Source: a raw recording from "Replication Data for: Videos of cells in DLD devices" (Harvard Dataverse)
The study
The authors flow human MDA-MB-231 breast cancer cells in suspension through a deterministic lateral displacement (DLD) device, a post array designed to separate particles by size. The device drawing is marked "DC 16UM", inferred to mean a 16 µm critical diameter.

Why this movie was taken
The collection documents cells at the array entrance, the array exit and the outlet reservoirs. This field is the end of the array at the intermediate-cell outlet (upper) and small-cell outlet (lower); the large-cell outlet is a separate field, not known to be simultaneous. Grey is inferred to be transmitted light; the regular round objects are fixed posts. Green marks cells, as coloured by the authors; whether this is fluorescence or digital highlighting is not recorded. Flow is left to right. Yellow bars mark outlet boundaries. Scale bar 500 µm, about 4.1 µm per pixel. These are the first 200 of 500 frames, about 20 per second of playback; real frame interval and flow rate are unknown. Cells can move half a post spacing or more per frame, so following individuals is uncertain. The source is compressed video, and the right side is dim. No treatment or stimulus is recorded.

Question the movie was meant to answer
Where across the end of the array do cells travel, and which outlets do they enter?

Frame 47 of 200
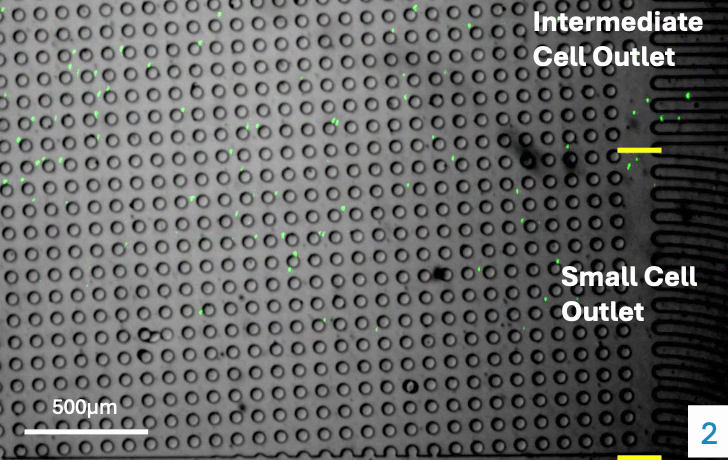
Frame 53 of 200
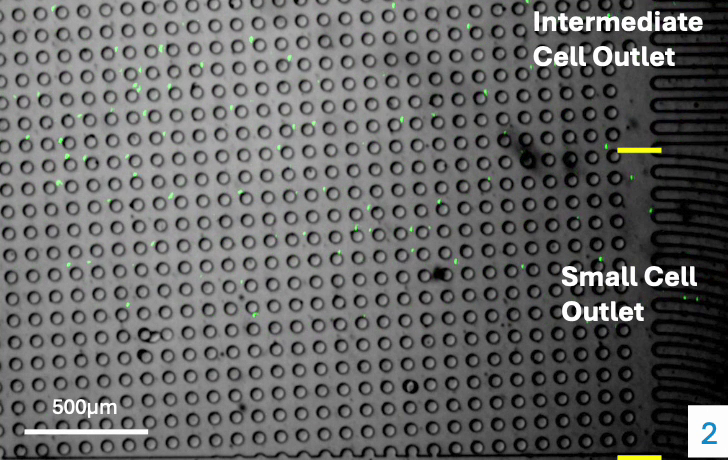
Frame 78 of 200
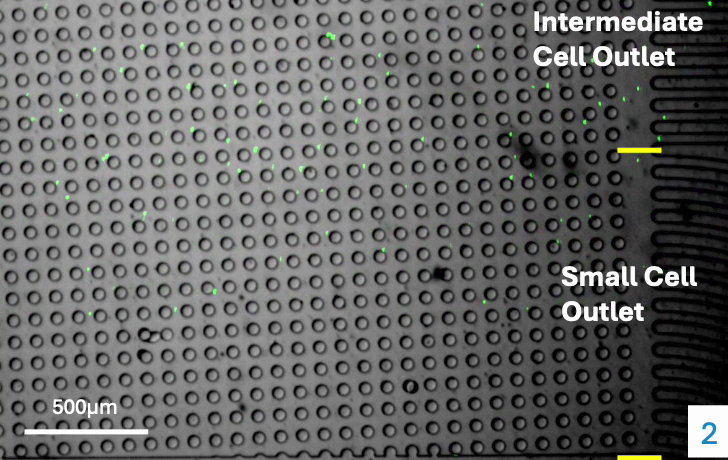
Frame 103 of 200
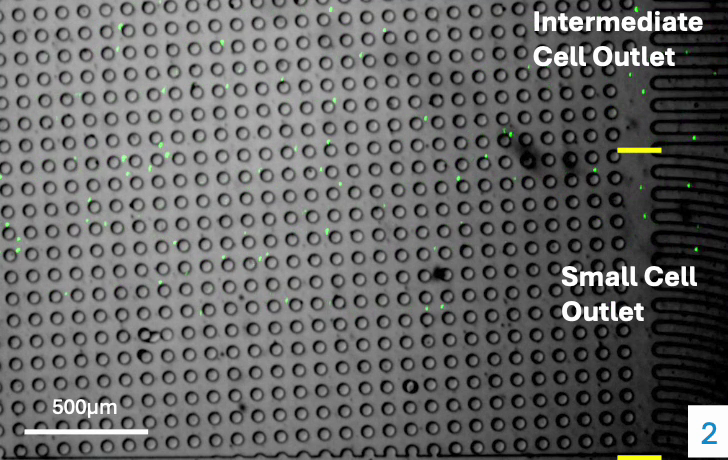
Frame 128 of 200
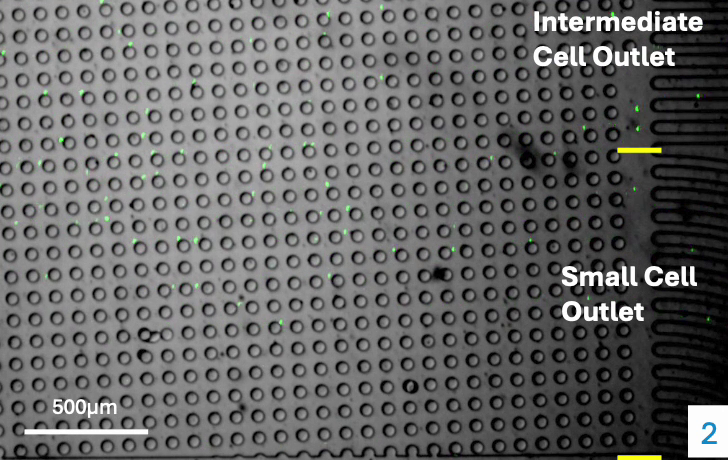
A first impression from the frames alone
Flow in the gap after the posts moves the effective outlet cutoff about one lane below the drawn boundary. Seen: cells leaving in the first lane below the boundary repeatedly rise in the post-free gap and probably enter the lowest intermediate channel (47-49, 162-165, 172-175, 193-197). Cells farther down the small-cell side leave level or fall (183-187). These cells have no posts left to bump them, so the final shift must come from the flow. Inference: unequal flow shares into the two channel sets, or simple fanning, decide the outlet of near-boundary cells. Counts by outlet would then not equal counts by lateral position in the array. The cause is not shown.

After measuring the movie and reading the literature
Flow past the posts reroutes borderline cells
In a chip that sorts cancer cells by size, 20 of 22 cells in the lane just below the marked outlet line were traced upward, after the last posts, into the neighbouring outlet, and none was seen entering the outlet on its own side.

Three tests that the cause needs cannot be run here: tracer streamlines, flow or resistance of each outlet, and a second recording of this boundary. What follows is firm about paths and provisional about why.

A DLD array spreads cells sideways by size, but the last step, from final post to outlet channel, crosses an open gap. The first reader proposed that flow there moves the real boundary between intermediate- and small-cell outlets about one lane below the drawn line. The paths are confirmed. Of 22 cells tracked in the first lane below the line, 20 entered the lowest intermediate channel, 15 by tracker and 5 completed by eye; two rose but were not followed to the end; none was seen entering a small-cell channel. The first small-cell channel showed no cells at all, even at a very low threshold, while its neighbours carried many. The next lane down, 8 of 8, went to the second small-cell channel. One cell leaving between these files grazed a finger tip and also went there. The split for cells is thus 80-135 um below the line; about one fifth of tracks leaving below the line are affected (approximate).

The projection first suggested these routes, but consecutive raw frames show them too, so it did not create them.

Unequal flow between the two outlets is the likeliest cause. Two cell files one lane apart end two channels apart, and in the best-matched channel pair cells move 1.64 times faster on the intermediate side (n=9 against 14). Three results weaken this: one intermediate channel is slow, the ratio over the wider set of channels is only 1.31, and cells in lower lanes are already slower inside the array. So unevenness may begin upstream of the gap, or sideways pressure from the tilted array may contribute. A channel blocked out of view is possible. Symmetric fanning fits poorly, because the neutral lane lies about three lanes below the bar.

The other exit field is a different boundary and not a replicate. Its lanes shift by about 10 px, not 30, and its divider is too dark to test.

The dataset record is silent on this, and its paper was not found. The principle is established: DLD outlets must be balanced because streamlines and particles follow the lower resistance (PMC5955588), and outlet resistance or flux moves the cutoff in other sorters. What is left is a measured case in one chip: here, outlet counts are not counts by position in the array. It says nothing new about the cells.

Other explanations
1. Simple symmetric fanning round the divider (about 5%). For: lanes far below go down. Against: the neutral lane is 216, not the bar; rise 27-31 px, fall 7-13 px.
2. Sideways flow from the array itself (e.g. a lateral pressure gradient in a tilted lattice let loose in the gap), or flow already uneven across the array (about 20%, alone or as main cause). For: strong sideways motion only in the gap; cells slower in lower lanes upstream, though slow lanes could also reflect zigzag paths close to posts. Against: sign reverses in the field and the rise is smaller at the large-cell exit. Not excluded.
3. Bar misplaced or lane intended for the intermediate outlet. The bar marks the divider correctly, but extending it into the array is our choice; the design intention is unknown. This would change the meaning, not the paths.
4. Blocked first small-cell channel (about 5% as main cause; one possible form of unequal resistance). For: no cells enter; debris is present nearby. Against: no plug seen at its mouth. Blockage out of view is untested.
5. Artefact (<2%). A maximum projection could merge separate cells into false paths, but frame-by-frame sequences show the same route. The 200-frame excerpt cannot create it, though rarer routes could be missed. Compression, dim light and the bar can hide faint cells; neighbouring equally dim channels show many.
6. Cell size, adhesion or migration (<2%): 20 of 22 behave alike within about 5 frames. Size not measured.

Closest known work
Nearest: PMC5955588 (opened, passages read), cascaded DLD modules. States that resistance must be balanced at DLD outlets and that with unequal resistances streamlines and particles follow the path of lowest resistance. Same principle, same kind of device. Left as new: only the lane-by-lane exit map for cells and its size (0.9-1.5 lanes) in this one chip; no new mechanism.
PMC7142704 (opened, passages): inertial sorter; output resistance ratio moves the dividing streamlines and cutoff size. Different sorter.
PMC5002493 (opened, passages): simulated pinched-flow sorter; changing one outlet's flux changes which outlet a cell enters. Simulation only.
PMC11506467 (opened, passages): DLD wall correction; the passages read concern side walls, not the exit gap.
PMC13118485 (opened, passages): Bayes outlet-routing probabilities in DLD; the passages read do not separate array position from exit routing.

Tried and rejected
Tracker speeds inside the array were discarded because the link prior biases them; a link-free pair correlation replaced them (its 60 px window truncates the fastest cells). The first four-against-four speed ratio was a choice of channels; including all measured channels but one lowers it from 1.56 to 1.31. Vertical velocities in the gap from the tracker used an upward prior at first and are used only for where the bend is. Top intermediate lanes were not mapped because text hides them. The divider at the large-cell exit was not resolvable. Cell size against route was not attempted: the spots are a few pixels wide.

